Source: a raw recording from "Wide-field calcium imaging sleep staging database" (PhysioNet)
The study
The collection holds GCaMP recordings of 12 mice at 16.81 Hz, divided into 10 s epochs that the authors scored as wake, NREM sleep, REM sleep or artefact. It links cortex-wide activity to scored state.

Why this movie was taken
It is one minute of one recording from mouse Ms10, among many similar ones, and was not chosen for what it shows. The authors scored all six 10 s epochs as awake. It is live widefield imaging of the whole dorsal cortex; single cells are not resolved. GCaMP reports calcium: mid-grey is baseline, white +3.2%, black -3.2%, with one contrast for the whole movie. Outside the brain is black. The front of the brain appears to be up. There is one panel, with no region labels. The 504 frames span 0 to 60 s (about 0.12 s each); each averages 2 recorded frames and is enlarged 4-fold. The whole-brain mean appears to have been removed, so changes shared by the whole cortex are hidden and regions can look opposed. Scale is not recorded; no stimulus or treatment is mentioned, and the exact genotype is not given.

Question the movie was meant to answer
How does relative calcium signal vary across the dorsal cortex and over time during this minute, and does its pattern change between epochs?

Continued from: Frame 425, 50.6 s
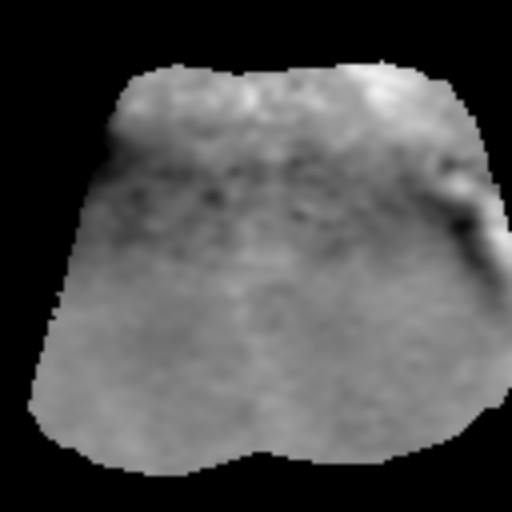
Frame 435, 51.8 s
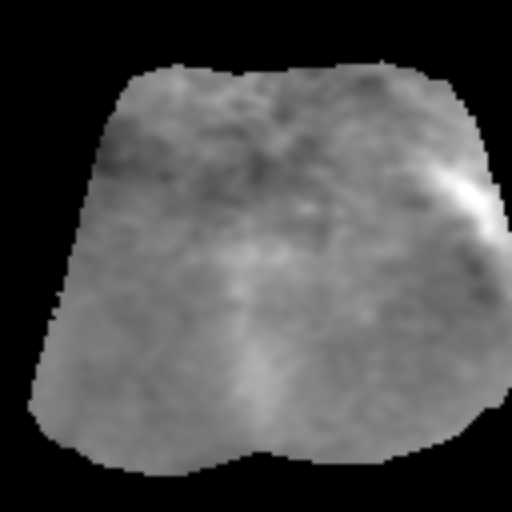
Sensorimotor cortex recovers unequally from the drop at 50.6 s. On the disturbed side the dark band is mostly gone by 50.8 s and the bright frontal rim fades with it. A fall and recovery this brief, as the margin flips back to a high, fits brain movement better than calcium clearing. The opposite hemisphere recovers over about a second and keeps a shallow anterolateral low, about -0.5%, at 51.8 s. Reduced motor-related input or blood volume could sustain that, but the low is continuous with the dark edge on that side, which recovers from about -2.4 to -1.3% over the same time, so tissue movement remains possible. A mottled low near the anterior midline persists or deepens from 51.4 s.

Retrosplenial cortex may be gaining relative activity: the posterior midline stripe strengthens from +0.4% at 50.6 s to +0.9% at 51.8 s, broadens posteriorly and joins a weak medial patch just behind the sensorimotor band. This steadier growth partly revives a neuronal source, perhaps as motor drive eases. However, it lies on the same midline path as the brief line at 48.7 s, and the simultaneous bright margin leaves sinus movement equally possible.

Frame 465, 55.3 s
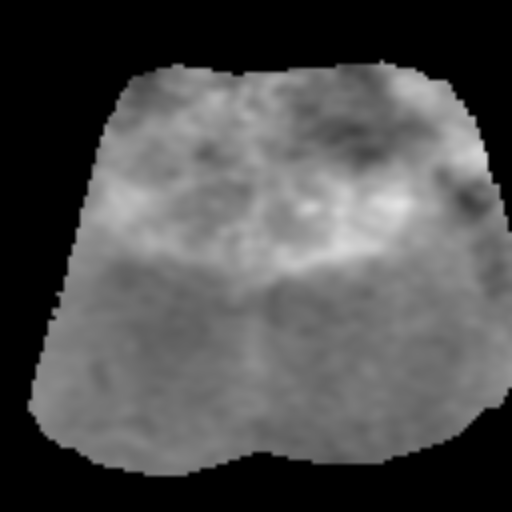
Sensorimotor cortex is engaged moderately for several seconds and then flashes bilaterally. At 52.4 to 52.7 s a band rises on both sides, strongest near the midline, while paired lows of about -0.7 to -1.1% appear behind it, the deepest posterior lows of the minute so far; they have largely evened out by 53.6 s. Mean removal of the bright margin explains under 0.2% of them, so parietal-visual activity probably falls relative to the front. Sensorimotor cortex on the disturbed side then stays near +0.6%. At 55.2 to 55.3 s an arc spans both hemispheres, strongest on the disturbed side (+1.6% laterally) and sharply bounded posteriorly. Thalamic and callosal drive with a sudden movement could recruit it. But it lasts only about two images, begins on the disturbed side as a thin curved line close to the path of the line at 48.7 s, and coincides with the margin flipping from high to low, so brain movement probably contributes much of it; its mirror-image spread to the opposite side is the best sign of neurons.

Frontal cortex on the disturbed side falls first, from about 52.5 s to -1.3% by 53.4 s, and stays low for over two seconds. This precedes the flash, so blood filling after it cannot be the cause; reduced frontal drive or a delayed vascular response to earlier activity remains possible.

The posterior midline stripe stays narrow and fades as the margin high weakens, which weakens the retrosplenial source I revived.

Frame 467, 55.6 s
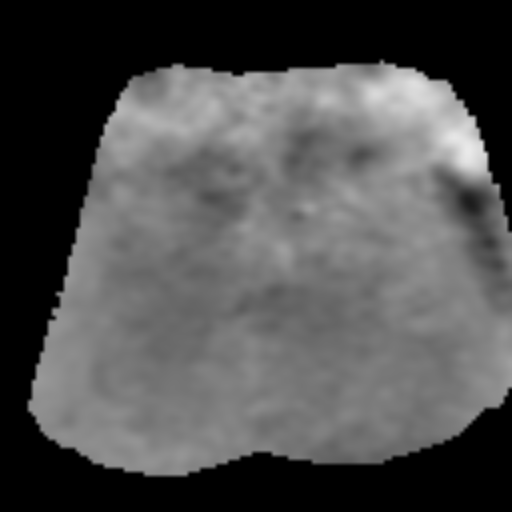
Sensorimotor cortex loses its bilateral flash almost as soon as it peaked. Most of the arc collapses on both sides by 55.5 s, leaving a weak patch near the midline that has nearly flattened by 55.6 s, and the sharp border with posterior cortex dissolves with it. Drive to the lateral areas may have ended first, as in earlier contractions toward the midline. However, the lateral part on the disturbed side loses about two-thirds of its signal between neighbouring images, 0.12 s apart. In other mice GCaMP6 half-decay takes about 0.14 s in the fastest line and 0.36 to 0.5 s in slower ones (PMC4177405), and the version used here is not given. Even the fastest would struggle to follow such a drop, so brain movement probably made up a large share of the arc.

Frontal cortex changes just as quickly: the low on the disturbed side shrinks to medial patches while a mottled low forms opposite, and the frontal rim brightens. That speed weakens my slow vascular explanation for the end of the frontal low. The margin low deepens and lengthens posteriorly beside a growing high, consistent with tissue shift or an obstruction. At these moments the margin alters the rest of the cortex by less than 0.1% through mean removal, so it cannot explain the collapse.

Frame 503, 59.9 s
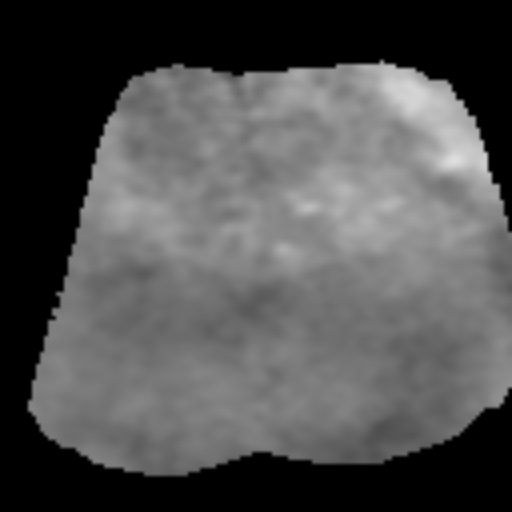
Sensorimotor cortex is recruited once more, in a slower bilateral bout. Its band is faint at 57.0 s, joins across the midline with a sharp posterior border by 58.4 s and is strongest near 59.0 to 59.4 s (about +0.5 to +0.7% medially). By 59.9 s the medial part loosens while the lateral parts remain high on both sides. Thalamic and callosal input during movement could sustain it. This gradual course fits calcium and GCaMP kinetics better than the collapse at 55.5 s did, and the band grows after the margin low has mostly cleared, despite a bright margin whose mean removal lowers the rest of the cortex by about 0.14%. The bright specks that regain contrast still suggest a vascular or motion component.

Frontal cortex opposite the disturbed margin falls before the band is fully developed, reaching -1.1% at 57.5 s, and recovers as the band peaks, almost fully by 59.9 s. A low that leads the bout cannot be blood filling after it, so reduced local drive seems likelier, though edge movement on that side is not excluded. Posterior cortex is also low on both sides, about -0.5 to -0.7% from 57.5 to 58.5 s, so frontal and parietal-visual areas do not simply alternate in opposing the band, as I suggested at 27.7 s.

Across the minute, such bouts recur within epochs without an abrupt switch at their boundaries, although the average pattern of the first 20 s, with a weaker band and a raised posterior midline edge, differs from that of the remaining 40 s. Both are consistent with continuous wakefulness.

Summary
The awake dorsal cortex repeatedly shifts relative calcium between frontal, sensorimotor and posterior areas. GCaMP pools calcium from many cell bodies and processes; thalamic input, callosal axons and movement feedback probably coordinate these areas, though none was measured. From near baseline at 0 s, a sensorimotor band rises by 0.7 s, becomes nearly mirror-image by 4.8 s, and fades by 6.9 s. Frontal cortex beside the disturbed margin then rises alone near 16.7 s, while the band is low, and is joined by sensorimotor cortex on that side from 18.8 to 20.0 s. Bilateral or alternating sensorimotor bouts follow near 23.9, 31.5, 41, 42.6, 45 and 59 s, with a weaker one near 49 s. Posterior somatosensory cortex rises on both sides at 22.9 s and from 35.8 to 36.4 s. By 59.9 s the last bout is loosening medially. The band's collapse at 50.6 s and its flash at 55.3 s each last about a quarter of a second and probably include much tissue movement. Saturated reversals at one margin, often with darkening of the opposite edge, are mostly non-neuronal. A bright line at 48.7 s follows the same path as a dark line at 16.2 s, so it marks a fixed vessel or skull suture. Mean removal of the margin signals shifts the rest of the cortex by no more than about 0.3%, so it exaggerates the pattern without creating it. Lows need not be silenced neurons.

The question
The movie answers this partly. Relative signal clearly varies: most of the cortex is near baseline at 0 s, one frontal-sensorimotor territory is high at 20.0 s, posterior somatosensory areas are high on both sides at 35.8 s, and a sensorimotor band stands ahead of lower posterior cortex at 49.1 and 59.9 s. Most changes happen within epochs, and handovers near 10, 30 and 40 s are gradual. One change is lasting: between about 17.5 and 24 s, across the 20 s boundary, the band goes from about 0.2% to about 0.7% above posterior cortex on average, and the posterior midline edge goes from high to low. Average maps on the two sides of 20 s correlate at only about 0.3 or less, against about 0.7 or more at 10 and 30 s, even with the outer edges left out. Arousal, posture or slow drift could cause this; the scored state stays awake, so the movie gives no sign of a sleep transition, but it is not independent proof. The fast change around 50 s straddles that boundary and probably includes movement. Shared activity is hidden, and neuronal, vascular and motion contributions cannot be fully separated; whether haemoglobin absorption was corrected here, as in an earlier Washington University study at the same frame rate (PMC5648115), is not stated.

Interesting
1. Sensorimotor bouts often recruit the hemispheres unequally, and once in sequence (31.5 then 31.8 s), yet over the whole minute the two sides fluctuate together with no lag resolvable at 0.12 s. A shared thalamic or callosal drive with unequal limb use could explain this. Confidence is moderate for the pattern, low for the cause. Film the limbs, measure lags at a higher frame rate without mean removal, and silence one hemisphere.

2. Frontal cortex sometimes opposes the sensorimotor band (5.5, 23.9 and 57.5 s, before the last bout peaks) and sometimes briefly joins it against posterior cortex (26.4 s). Frontal drive may depend on the type of movement or arousal. Confidence is low to moderate, because blood, edge movement and mean removal could contribute. Confirm haemodynamic correction, and add pupil and whisker tracking and local electrodes.

3. The disturbed margin's repeated reversals, sometimes with changes at the opposite edge (5.5, 31.8, 37.3, 42.6 and 48.7 s), may mark grooming or head movement. The deepest low averages only about 5% below baseline, so a shadow or tissue shift is as likely as an opaque limb. Confidence is moderate that they are largely non-neuronal, low for grooming. Synchronise behavioural video and image a calcium-insensitive fluorophore.

